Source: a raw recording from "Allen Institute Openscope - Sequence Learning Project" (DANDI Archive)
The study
Head-fixed mice on a running wheel passively watch three 2 s natural movie clips (A, B, C) while four visual cortical areas are imaged at two depths each. Sessions with random order come before and after training sessions, in which A-B-C is repeated 500 times and followed by random order.

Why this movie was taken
It is one recording of many, an excerpt of a training session (repeats 306-316, 31 min in; one earlier training session on record), not chosen for its content. Awake female mouse 677038, 103 days old, Cux2-CreERT2;Camk2a-tTA;Ai93: GCaMP6f in upper-layer excitatory neurons, brighter when a cell fires. Two-photon imaging of anteromedial visual cortex (AM), one plane 171 µm deep. Left: fluorescence. Right: same field as dF/F against each pixel's median in this clip, 0% (black) to +32% (white), more smoothed; steady brightness is removed, and flickering speckle is noise. 142 frames, 0 to 59.26 s, about 0.42 s apart, each averaging 4 raw frames; motion-corrected. Pixels 1.2 µm. Clips run back to back: B from -1.2 s, C 0.8, A 2.8, B 4.8, and so on every 2 s. Recorded running speed is 0 throughout.

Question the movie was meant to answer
Do cells in this area change brightness during the clips, which ones and when, and is any change tied to a particular clip or place in the sequence?

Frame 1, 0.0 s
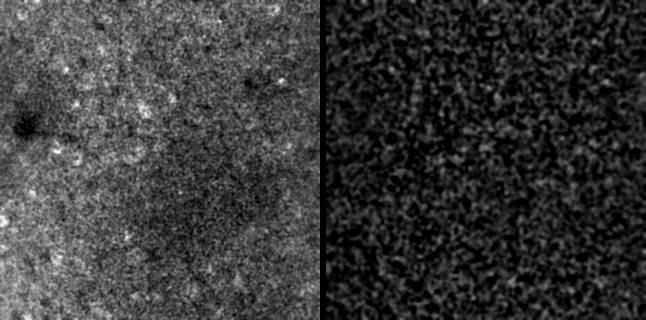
The cells here are excitatory pyramidal neurons of upper cortex, probably layer 2/3 at this depth, in AM, a higher visual area that in other work receives input from primary visual cortex and higher-order thalamus and connects with cingulate and retrosplenial cortex. When such a neuron spikes, calcium enters through voltage-gated channels, binds GCaMP6f and brightens the cell, fading over several hundred milliseconds, so each 0.42 s frame reports recent firing rather than single spikes. The experiment asks whether these neurons are driven by particular clips, and whether hundreds of A-B-C repeats have made their firing depend on sequence position. With the mouse stationary, running cannot explain changes, though arousal, whisking or eye movements could.

The network is now about 1.2 s into clip B and appears quiet. A scattered minority of somata stand out, some as small rings because GCaMP is largely kept out of the nucleus, against diffuse neuropil of dendrites and axons; the dark patches are probably blood vessels. Their brightness alone may reflect indicator level or resting calcium rather than firing. The dF/F map holds only speckle, with no convincing cell-sized rise, which fits sparse layer 2/3 firing but cannot exclude isolated spikes below the noise.

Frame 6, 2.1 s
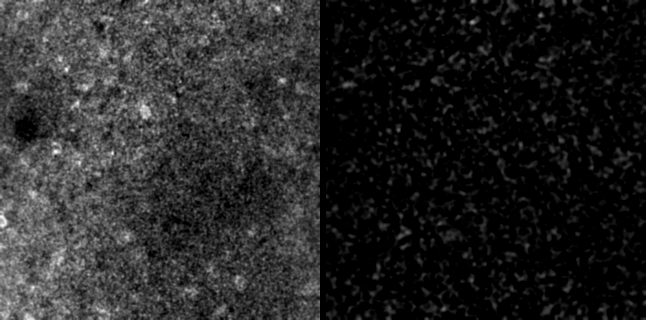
The network passes from clip B into clip C, which began at 0.8 s, without any neuron giving a convincing calcium response. No soma brightens and then fades over successive frames on the dF/F map, and the cells bright at the start, including the ring-shaped ones, remain the bright ones 1.3 s into C. Their persistence favours steady indicator level or resting calcium over a fresh burst of spikes. One clip change says little about tuning, since layer 2/3 cells fire sparsely and a lone spike could be lost in the noise.

The field as a whole does drift, rising slightly around 1.3 s and reaching its lowest level at 2.1 s. Dim and bright parts of the field fall by nearly the same amount, and the cells do not shift sideways. Firing in the neuropil's axons and dendrites should change most where indicator is dense, so an added offset fits better, perhaps stimulus-screen light reaching the detector. One clip cannot show whether C sets its timing.

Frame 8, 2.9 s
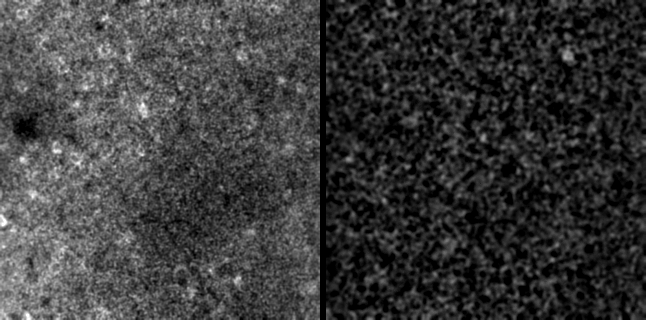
One pyramidal neuron in the upper part of the field has probably just fired. A soma-sized patch stands about 11% above its surroundings on the dF/F map at 2.9 s, where nothing comparable showed at 2.1 or 2.5 s, and a ring-shaped cell now stands out at the matching place in the fluorescence. A short burst of spikes could load GCaMP6f this fast, but a slight axial shift could also bring a soma into focus. A decay over the next frames would favour firing.

Clip A began at 2.8 s, so this averaged frame straddles the change, and late C or the onset of A could equally be the drive.

The whole field dips further at 2.5 s, then rises abruptly at 2.9 s. The rise is almost equal in the dimmest and brightest parts of the field, whereas many responding axons and dendrites should add most where indicator is dense. Added light from the screen as A appears therefore fits better than neuropil drive or brain movement, though one transition cannot decide.

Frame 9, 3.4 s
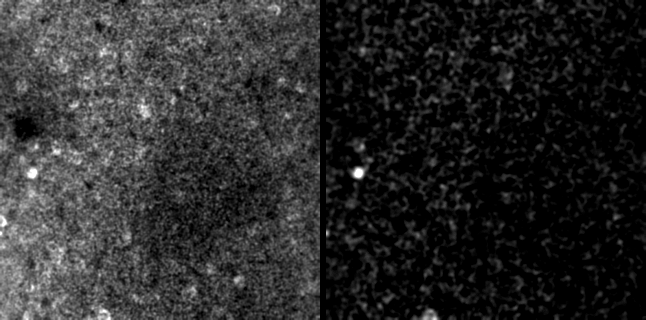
Two pyramidal neurons have probably just fired, about 0.6 s into clip A. One, near the dark vessel-like patch, goes from inconspicuous at 2.9 s to among the brightest cells here, reaching the top of the dF/F scale (at least +32%) within one frame. That speed suits a burst of spikes opening calcium channels and loading GCaMP6f. A second, ring-shaped cell at the lower edge rises about half as much. Two fainter rises join them, a soma between the first cell and the vessel-like patch and a small crescent-shaped source further toward the upper left, perhaps from a few spikes each. The rest of the network stays at noise level, so the activity is sparse.

The field as a whole falls back as these cells rise, so a general signal gain cannot explain them; an axial shift still could, and a gradual fade would argue against it. That brief field-wide rise now looks less like sustained neuropil drive by A.

The cell that stood out at 2.9 s has already sunk into the noise, leaving either a small, quickly cleared transient or a passing focus change. Tuning to A needs later repeats, the next at 8.8 s.

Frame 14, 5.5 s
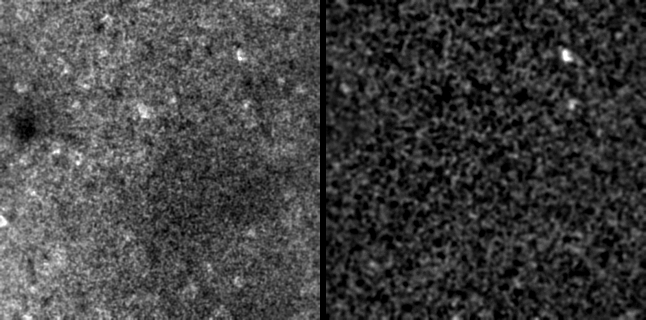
As clip A gives way to B, which began at 4.8 s, firing builds up in a pyramidal cell in the upper part of the field. It lies where a soma rose briefly at 2.9 s, so it is probably the same neuron. It hovers just above noise at 3.8 and 4.6 s, is clear at 5.0 s, and peaks at 5.5 s about 22% above its surroundings. This stepwise climb probably reflects several spikes whose calcium adds up faster than it is cleared. A neighbour below it rises more weakly at 5.5 s. Both stand well above the field-wide rise at 5.0 to 5.5 s, which again is nearly equal in dim and bright regions and so looks more like added light than neuropil drive.

The cell near the vessel-like patch falls to a faint remnant by 3.8 s and into noise by 4.2 s, while the lower-edge cell stays bright at 3.8 s before disappearing. Separate time courses favour individual firing over one shared axial shift, though the drops are steep.

B could drive the new neighbour and strengthen the upper cell, but that cell was active on and off before B began, so B is not its only drive; B's return at 10.8 s will test this.

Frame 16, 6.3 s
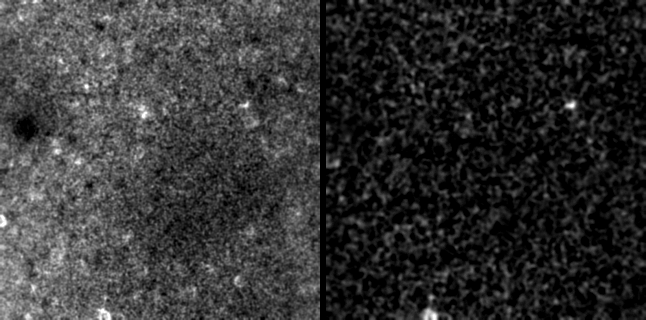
Activity keeps moving between individual neurons as clip B runs from 0.7 to 1.5 s. The upper cell that peaked at 5.5 s is dimmer but clear at 5.9 s and near noise by 6.3 s, as expected when spiking stops and calcium is pumped out. Its neighbour below instead stays up and is brighter at 6.3 s, probably from continued or later spikes. These opposite courses make one shared focus shift an unlikely cause for the pair.

A compact source by the left edge reaches the top of the dF/F scale at 5.9 s, from nothing at 5.5 s, and leaves only a remnant at 6.3 s; it could be a small soma profile or a dendrite that clears calcium fast. At 6.3 s the ring-shaped neuron at the lower edge, which was active 0.6 to 1.0 s into A, brightens again to about 20% although the field as a whole dims, so it has probably fired a second time.

That neuron's return 1.5 s into B argues against a strict preference for A. The staggered onsets of the others could reflect different moments within B or spontaneous firing; one presentation cannot say.

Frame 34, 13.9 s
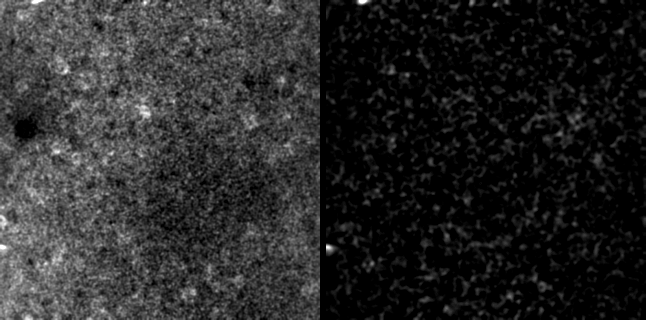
Firing passes between single cells over the next A-B-C cycle, and the B cells do not repeat when B returns. The lower-edge ring cell stays bright at 6.7 s, drops at 7.1 s and rises weakly again at 7.6 s, 0.8 s into C, so it probably fired a few more spikes. The upper B cell, clear 0.2 to 1.1 s into the first B, stays in the noise throughout the next, and the lower-edge cell is absent too. This favours unreliable or spontaneous firing over a response to every B.

The cell near the vessel-like patch is silent through the second A and rises only weakly (about 14%) at 10.9 s, as B begins, so A does not reliably drive it. The small crescent-shaped source at the upper left does brighten at 9.7 s, 0.9 s into A, close to its faint rise in the first A.

Late in B, at 12.6 s, a lower-centre soma brightens strongly and a neighbour more weakly. Both are gone by 13.0 s, when two different somata, one above the vessel-like patch and one lower left, rise by 22 to 28% for a single frame. At 13.9 s, 1.1 s into C, two edge sources light up, probably cells or processes cut by the border. Landmarks do not shift sideways, which favours firing.

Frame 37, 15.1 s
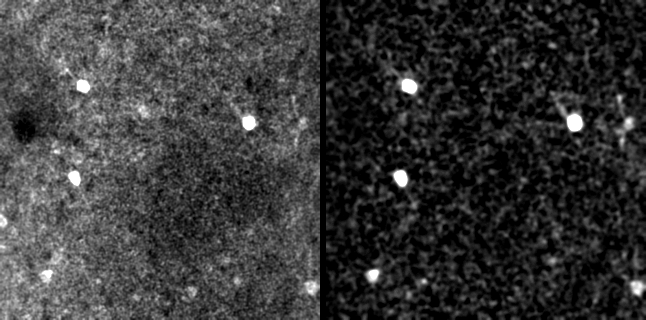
Several pyramidal neurons are now active together across the change from clip C to A at 14.8 s, the densest firing so far. A cell on the right starts first, brightening sharply as a ring at 14.3 s, 1.5 s into C, to about 44%, and staying near 50% through 15.1 s. Its oblique process also lights up, probably a dendrite loaded by back-propagating spikes, which makes sustained bursting likelier than a focus shift. This cell therefore cannot be responding to A's onset.

By 15.1 s, 0.3 s into A, two cells on the left reach the top of the scale and two near the lower corners rise less. The upper-left cell and the lower-right one already show hints at 14.7 s, so late C, A's onset or an arousal change could have recruited them. The accompanying field-wide rise is much weaker.

The edge sources of 13.9 s fade over two frames, still faintly present at 14.3 s, while landmarks stay within half a micrometre of their usual place. Firing in cells or processes cut by the border therefore seems likelier than movement there.

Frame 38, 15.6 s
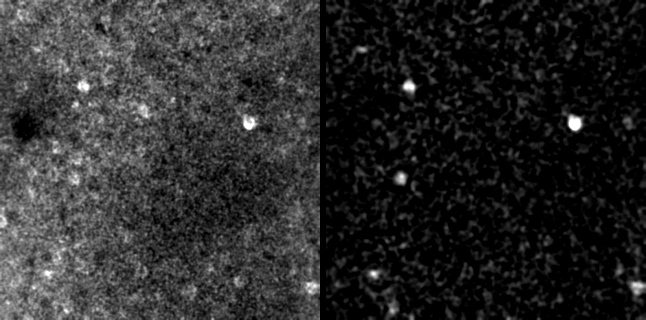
The shared burst is ending cell by cell about 0.8 s into clip A, as some of the active neurons probably stop spiking and pump out their calcium. The middle-left cell falls from 47 to 22% and the lower-left cell from 27 to 17%. The upper-left cell hardly drops relative to its surroundings (32 to 27%); its fade on the map mostly follows the dimming field. A small source near the right edge, with thin processes that were also lit at 15.1 s, sinks to a trace.

The bright right-hand neuron keeps its soma near 40%, although its ring shape shows again in the fluorescence, so it has probably passed its peak. The outer part of its oblique dendrite is lost and the inner part has halved, as expected if a thin process, with more membrane per volume, clears calcium faster than the soma. The lower-right cell barely changes. Such unequal declines favour separate calcium clearance over a focus shift.

The small crescent-shaped source at the upper left, lit 0.9 s into the previous A, is lit again. Three A clips in a row now show it near the same moment, so it is a candidate for clip-timed firing; A's return at 20.8 s will test it.

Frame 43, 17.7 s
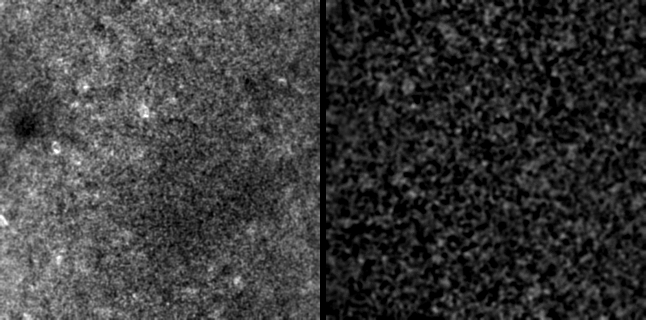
The burst gives way to silence, but not as one fading event. At 16.0 s, 1.2 s into clip A, the lower-right edge cell rises again, from 21 to 38%, and the upper-left cell holds near 30%, while the right-hand neuron drops from 41 to 15% and the middle-left cell to 10%. Such opposite courses suggest renewed or continued spiking in some cells as others clear calcium. The upper-left cell is still at 33% at 16.4 s, so it has probably fired for more than a second rather than briefly at A's onset.

The edge cell falls to a trace by 16.4 s and the upper-left cell is lost by 16.8 s. Fast GCaMP6f decay after an abrupt stop in spiking allows this, and landmarks show no sideways shift, so border movement is unlikely.

By 17.7 s, 0.9 s into B, no soma clearly responds. The field rises from 17.2 s, as it did early in the B at 4.8 s. The rise is again equal in dim and bright regions, which fits added light better than neuropil firing.

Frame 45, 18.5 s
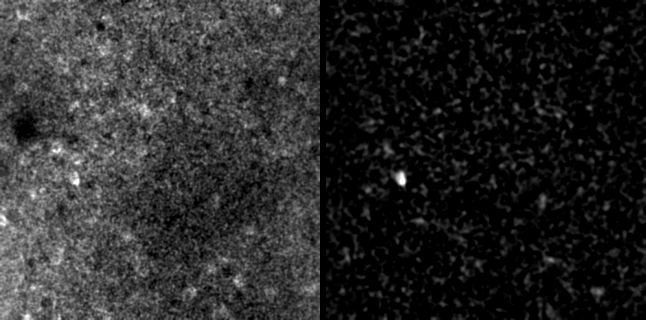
Part of the earlier burst becomes active again late in clip B, joined by new cells, ending the silence. By 18.1 s, 1.3 s into B, the middle-left neuron that fired at 15.1 s returns to about 40%, and the upper-left neuron of that burst rises more weakly. A right-hand cell and two somata near the lower edge, silent in the burst, rise by 20 to 27%, with a faint neighbour beside the left cell. Only the upper-left cell has even a faint hint at 17.7 s, so most onsets fall within one frame. Shared input, or a brief arousal or eye-movement signal, probably recruited them.

By 18.5 s the left cell alone remains strong, with a ring-like outline, probably from continued spiking or a larger calcium load. The right-hand cell and one lower-edge cell leave traces and the others are near noise. Landmarks stay sharp in this dimmer frame, so a passing focus shift is a poor explanation for the losses.

The two returning neurons fired in A before and late in B now, which argues against tuning to either clip. All this precedes clip C at 18.8 s, so C's onset cannot be the trigger. B's return at 22.8 s will test whether late B drives the group.

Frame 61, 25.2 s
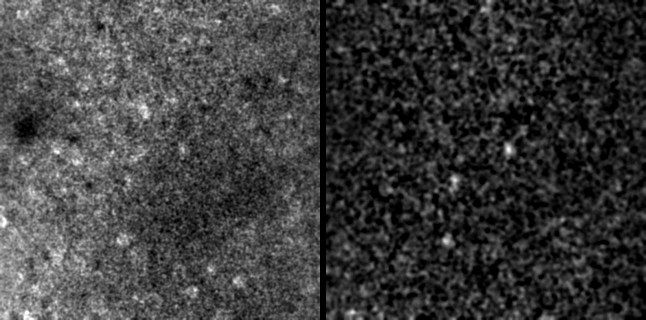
Firing becomes sparse again, with neurons active mostly in turn before a small group appears. The left cell bright at 18.5 s is silent by 18.9 s. The soma beneath the dark vessel-like patch, which fired 0.6 s into A at 3.4 s, is active again: it reaches 28% at 20.6 s, late in C, dips as A begins and returns to 27% at 21.4 s, 0.6 s into A. The second peak matches its earlier clip time, but it began before A and skipped the A at 8.8 s, so A drives it weakly if at all. At 21.0 s several other sources, including the upper cell of the first B, rise weakly for one frame. By 21.9 s a different neuron, left of centre, peaks at 27%, probably after a burst of spikes.

Neither the upper-left burst neuron nor the crescent-shaped source responds in this A, which ends the latter's run of three. The late-B group is missing throughout the B from 22.8 to 24.8 s, so that event was probably spontaneous or state-related.

At 25.2 s, 0.4 s into C, three central somata rise modestly. The whole field is also at its brightest, having climbed since before C, so their excess over it, not the field's rise, suggests firing.

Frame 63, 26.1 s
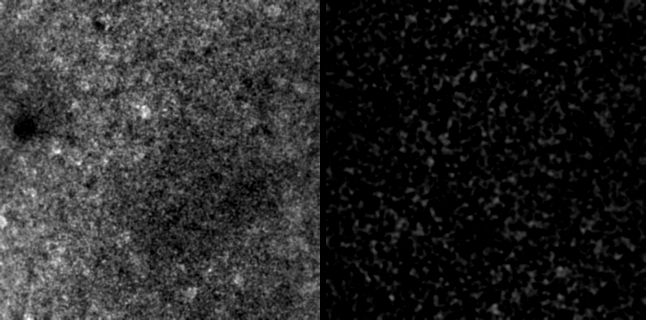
The small group hands firing on once more before clip C falls silent. Of the three central somata, the lowest stays bright at 25.6 s, 0.8 s into C, while the other two sink into noise, as small GCaMP6f transients can. A different neuron, left of centre, reaches the top of the dF/F scale within that one frame, probably from a burst of spikes, and two weaker rises appear to the right.

By 26.1 s none of them stands out, and the strongest has dropped from about 29 to 7% relative to its surroundings. A loss of this size in one frame is usual for the cells here, and landmarks have not moved, so the burst probably just ended. The silence still cannot exclude isolated spikes: in other work on this mouse line, at resolution like that of a population recording, about 16% of single spikes and 24% of pairs were detected [PMC8060029].

The field also drops, as it did 1.3 s into C at 2.1 s, and across earlier clips it often rose early and dimmed later. Dim and bright regions lose nearly the same amount, which favours stimulus-screen light over onset-driven neuropil.

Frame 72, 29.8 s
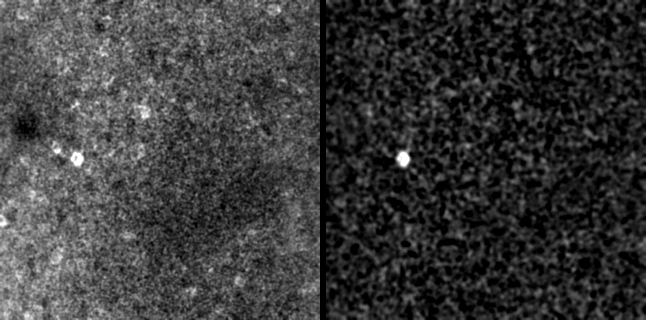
After a nearly silent clip A, a single pyramidal neuron fires strongly 1.0 s into clip B. Just below and beside the vessel-like patch, it goes from noise at 29.4 s to the top of the dF/F scale and one of the brightest somata by 29.8 s. A burst of spikes probably loaded its GCaMP6f. The steadily bright source beside it does not rise on the map, arguing against a local focus shift. Before that, only a lower-left soma stands out, moderately at 28.6 s late in A; it is gone by 29.4 s although the field is brighter, so general dimming did not hide it.

The field itself repeats its pattern: a brief rise at A's onset, lost by 27.3 s, as at 2.9 s, then a longer rise during B. This strengthens a clip-locked origin, either neuropil drive or screen light. The vessel-like patch, presumably poor in neurites, also seems less dark during B, so I lean toward screen light.

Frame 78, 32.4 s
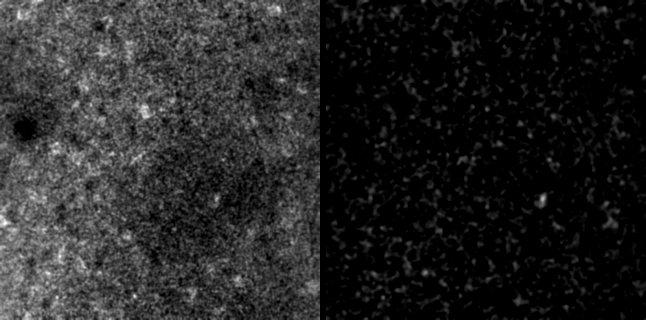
A scattered group of neurons fires together in the middle of clip C, then falls silent before A. The strong B cell drops from 25 to 7% by 30.3 s, an ordinary fast GCaMP6f decay here, so its burst was probably brief. At 30.7 s, 1.9 s into B, the compact left-edge source of 5.9 s lights up again for one frame, a second B for it but later in the clip.

At 31.5 s, 0.7 s into C, a ring-shaped upper soma, a source at the top border and weaker right-hand and lower-left cells rise from noise. By 31.9 s the lower-left cell is stronger and cells near both upper corners join. They stay up as the field dims, so screen light cannot explain them; shared input or arousal could. At 32.4 s these cells are lost and one small central-right source appears, the right-hand cell of the late-B group at 18.1 s.

The top-border source also lit 1.1 s into C at 13.9 s, but not in the two Cs between. The previous C recruited mainly central cells at 0.4 to 0.8 s, so C may favour activity without fixed membership. The late-C field drop now recurs after 2.1 and 26.1 s, strengthening a clip-locked origin, more likely light than neuropil.

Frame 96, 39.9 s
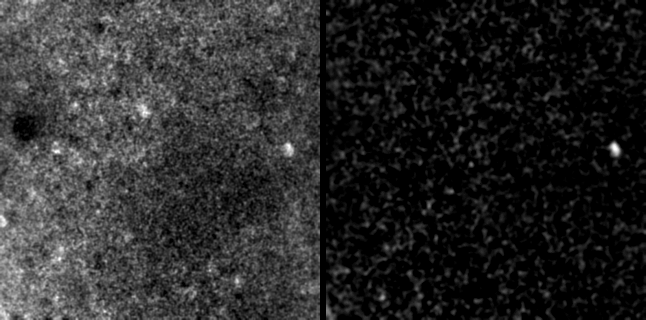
Two familiar neurons fire through clip A, and then one near the right edge gives the longest response so far. The right-hand neuron of the 14.3 to 16.0 s burst and the lower-edge ring cell of 3.4 and 6.3 s rise from 33.2 s, 0.4 s into A, peak at 34.5 s (52 and 39%) and are lost by 35.7 s. Both have now fired in two As, but not in those between, and the right-hand neuron began before A the first time.

The right-edge soma appears at 34.9 s, just as B starts. It swells to about 46% by 36.6 s, lighting a short process that is probably a proximal dendrite, then declines smoothly to 26% at 39.9 s. A small source beside it, its dendrite or another cell, lights in the same frame and is lost by 37.4 s. Other cells here lose most of their signal within a frame, so spiking probably outlasted several clips, tying it to none, unless this cell clears calcium unusually slowly.

No group fires at 37.4 s, but at 37.8 s, 1.0 s into C, the ring-shaped upper soma of 31.5 to 31.9 s fires again at nearly the same clip time. It was silent in earlier Cs, so this is only a candidate. The field is bright early in C and low at 38.7 s, so its clip-locked pattern holds.

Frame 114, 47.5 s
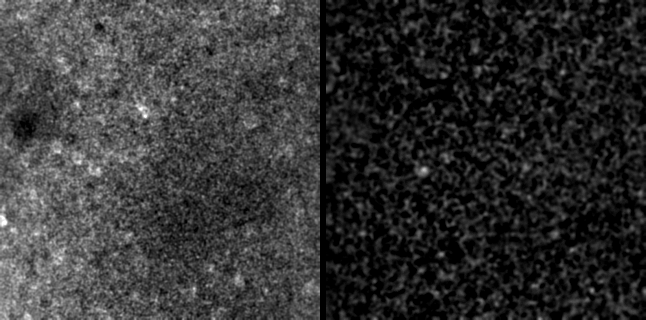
The long-firing right-edge neuron finally stops, after staying bright for more than a full A-B-C cycle. It is still at 17% at 41.2 s, 0.4 s into clip B, about 9% by 42.4 s and only a faint residue at 43.7 s. Its response began near the previous B's onset but declines through this one, so B probably does not drive it. More likely its repeated spiking ended and calcium was pumped out.

After a mostly quiet C, the lower-edge ring cell fires strongly at 45.8 s, 1.0 s into A, with a source at the left border, and stays bright to 46.7 s, joined by a neighbour. The field is dim then and landmarks do not shift, so repeated spiking is likelier than screen light or border movement. This is the ring cell's third active A of eight, at varying times and with one response in B, so any preference for A is weak.

Late in A, at 46.7 s, a left-of-centre soma rises to about 26%, before B begins. It peaks near 31% at 47.1 s, 0.3 s into B, when the lower-edge cells are already lost, and the modest signal at 47.5 s is its fading tail.

The field brightens early in A and B and dims late, again fitting a clip-locked signal.

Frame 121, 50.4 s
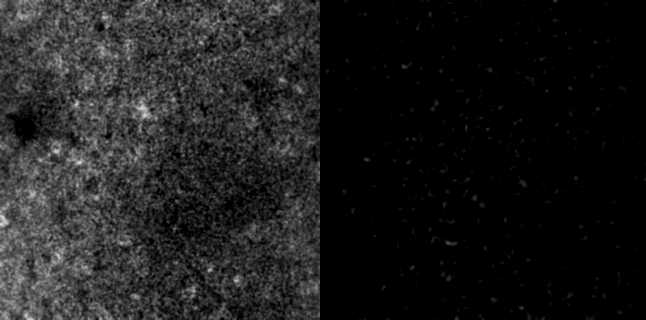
The network settles toward silence as clip B gives way to C, with no neuron sustaining a calcium response. The left-of-centre soma, strong at 47.1 s, is lost in the noise by 47.9 s, so its spiking probably stopped early in B and its calcium cleared within a second. The lower-right neuron of the 15.1 s burst rises weakly (about 11%) at 47.9 s. As B ends at 48.8 s, two left-edge sources appear. The lower is the compact source of 5.9 and 30.7 s, now in its third B, each time in the second half of the clip. The upper strengthens at 49.2 s, 0.4 s into C, and is gone by 49.6 s. Landmarks do not shift sideways, so firing explains them better than movement.

No group fires at 49.6 s, 0.8 s into C, or at 37.4 s, so C does not reliably recruit one.

The field instead brightens at 49.6 s and falls very low by 50.4 s, repeating the late-C drop. The vessel-like patch darkens too, while steady cells remain visible, which suits loss of added screen light better than reduced neuropil firing. Small transients could be hidden in this dim phase, but a strong burst should still show.

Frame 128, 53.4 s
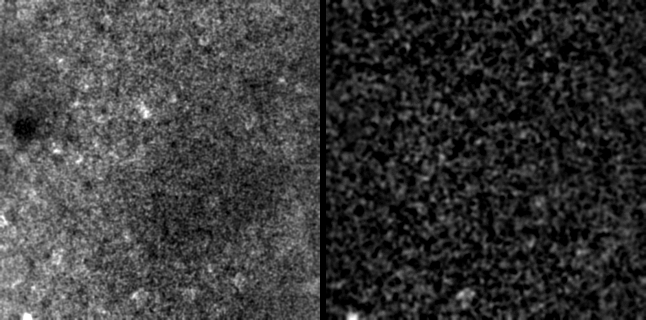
A small group of pyramidal neurons fires together late in clip A, after a quieter start to the clip. As A begins, a compact upper-left source reaches the top of the dF/F scale at 50.9 s and persists, dimmer, at 51.3 s. It is smaller than most somata here, so it may be a dendrite in cross-section or the edge of a cell. It also rose just after A began at 21.0 and 39.1 s, but at other times too, so it is only a weak candidate for onset drive.

At 52.5 s, 1.7 s into A, three somata rise strongly from noise and an upper one rises weakly. One strong responder had looked steadily bright throughout, so high resting fluorescence does not mark an unresponsive cell. By 53.0 s only the centre-right neuron stays strong, now rounder, probably from continued spiking; it leaves a trace at 53.4 s. Its persistence argues against a passing focus shift, at least for this cell. It also fired at 18.1 s in B and 32.4 s in C, so no one clip owns it.

The group precedes B at 52.8 s, so B cannot have triggered it. Of the lower-edge sources at 53.4 s, one is the neighbour that fired at 46.2 s and another is cut by the border. The field brightens again early in B, as before.

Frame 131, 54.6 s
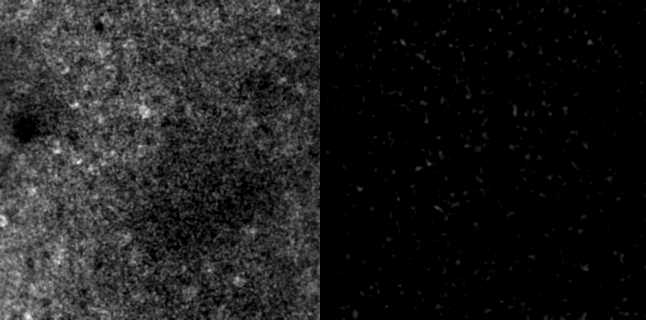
Two lower-edge sources carry the only clear activity as clip B runs from 0.6 to 1.8 s, and then the plane goes quiet before C at 54.8 s. The lower-centre source is modest and broad at 53.4 s (about 13%), and compact and near 24% by 53.8 s. It is the soma that fired 1.4 to 1.9 s into A at 46.2 to 46.7 s, so its activity is not confined to one clip. The border-cut source beside the lower-left corner stays bright across both frames. Several spikes adding calcium could explain this, and two-frame persistence without a sideways shift makes firing likelier than movement.

Both are lost at 54.2 s, as expected here when a burst stops. The steadily bright upper cell, which fired at 52.5 s, is back at its usual level by 53.8 s, and other landmarks keep their contrast, so its dimming is probably calcium clearance rather than a focus shift.

The field dims from 54.2 s and is very low by 54.6 s, a late-B version of the clip-locked drop. With the map so suppressed, weak transients could be hidden, though a strong burst should still show.

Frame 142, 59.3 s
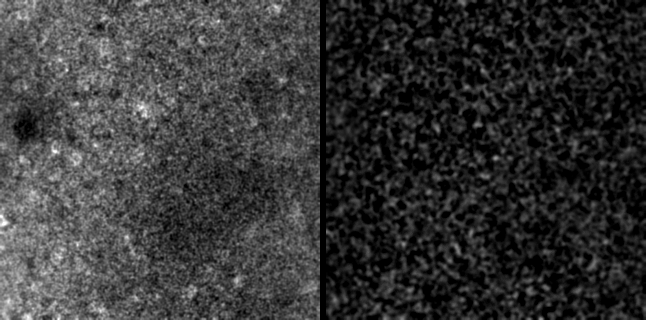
Firing stays sparse to the end, with familiar neurons returning at new clip times. The lower-edge soma of 53.8 s rises again from 55.1 s and peaks near 27% at 55.5 s, 0.7 s into C, alongside a border-cut source on the left. By 56.3 s both are lost and the upper cell that fired early in B at 5.5 s is strongly active instead, near 31% and 1.5 s into C, having shown a hint at 55.9 s. The field is dim then, so screen light cannot explain it. Its loss by 56.7 s suits a short burst cleared quickly. Clip A brings only faint lower-left rises at 58.4 s, but at 58.8 s, as A gives way to B, a soma left of centre jumps to about 31% for one frame. At 59.3 s, 0.5 s into B, no soma exceeds the noise.

The field again dims late in C and A and is bright early in B, the most repeatable clip-locked feature here, more likely screen light than neuropil. Several neurons have fired repeatedly, but mostly in different clips or in a minority of repeats, so none is shown to follow a clip or sequence position; about ten repeats cannot exclude weak tuning.

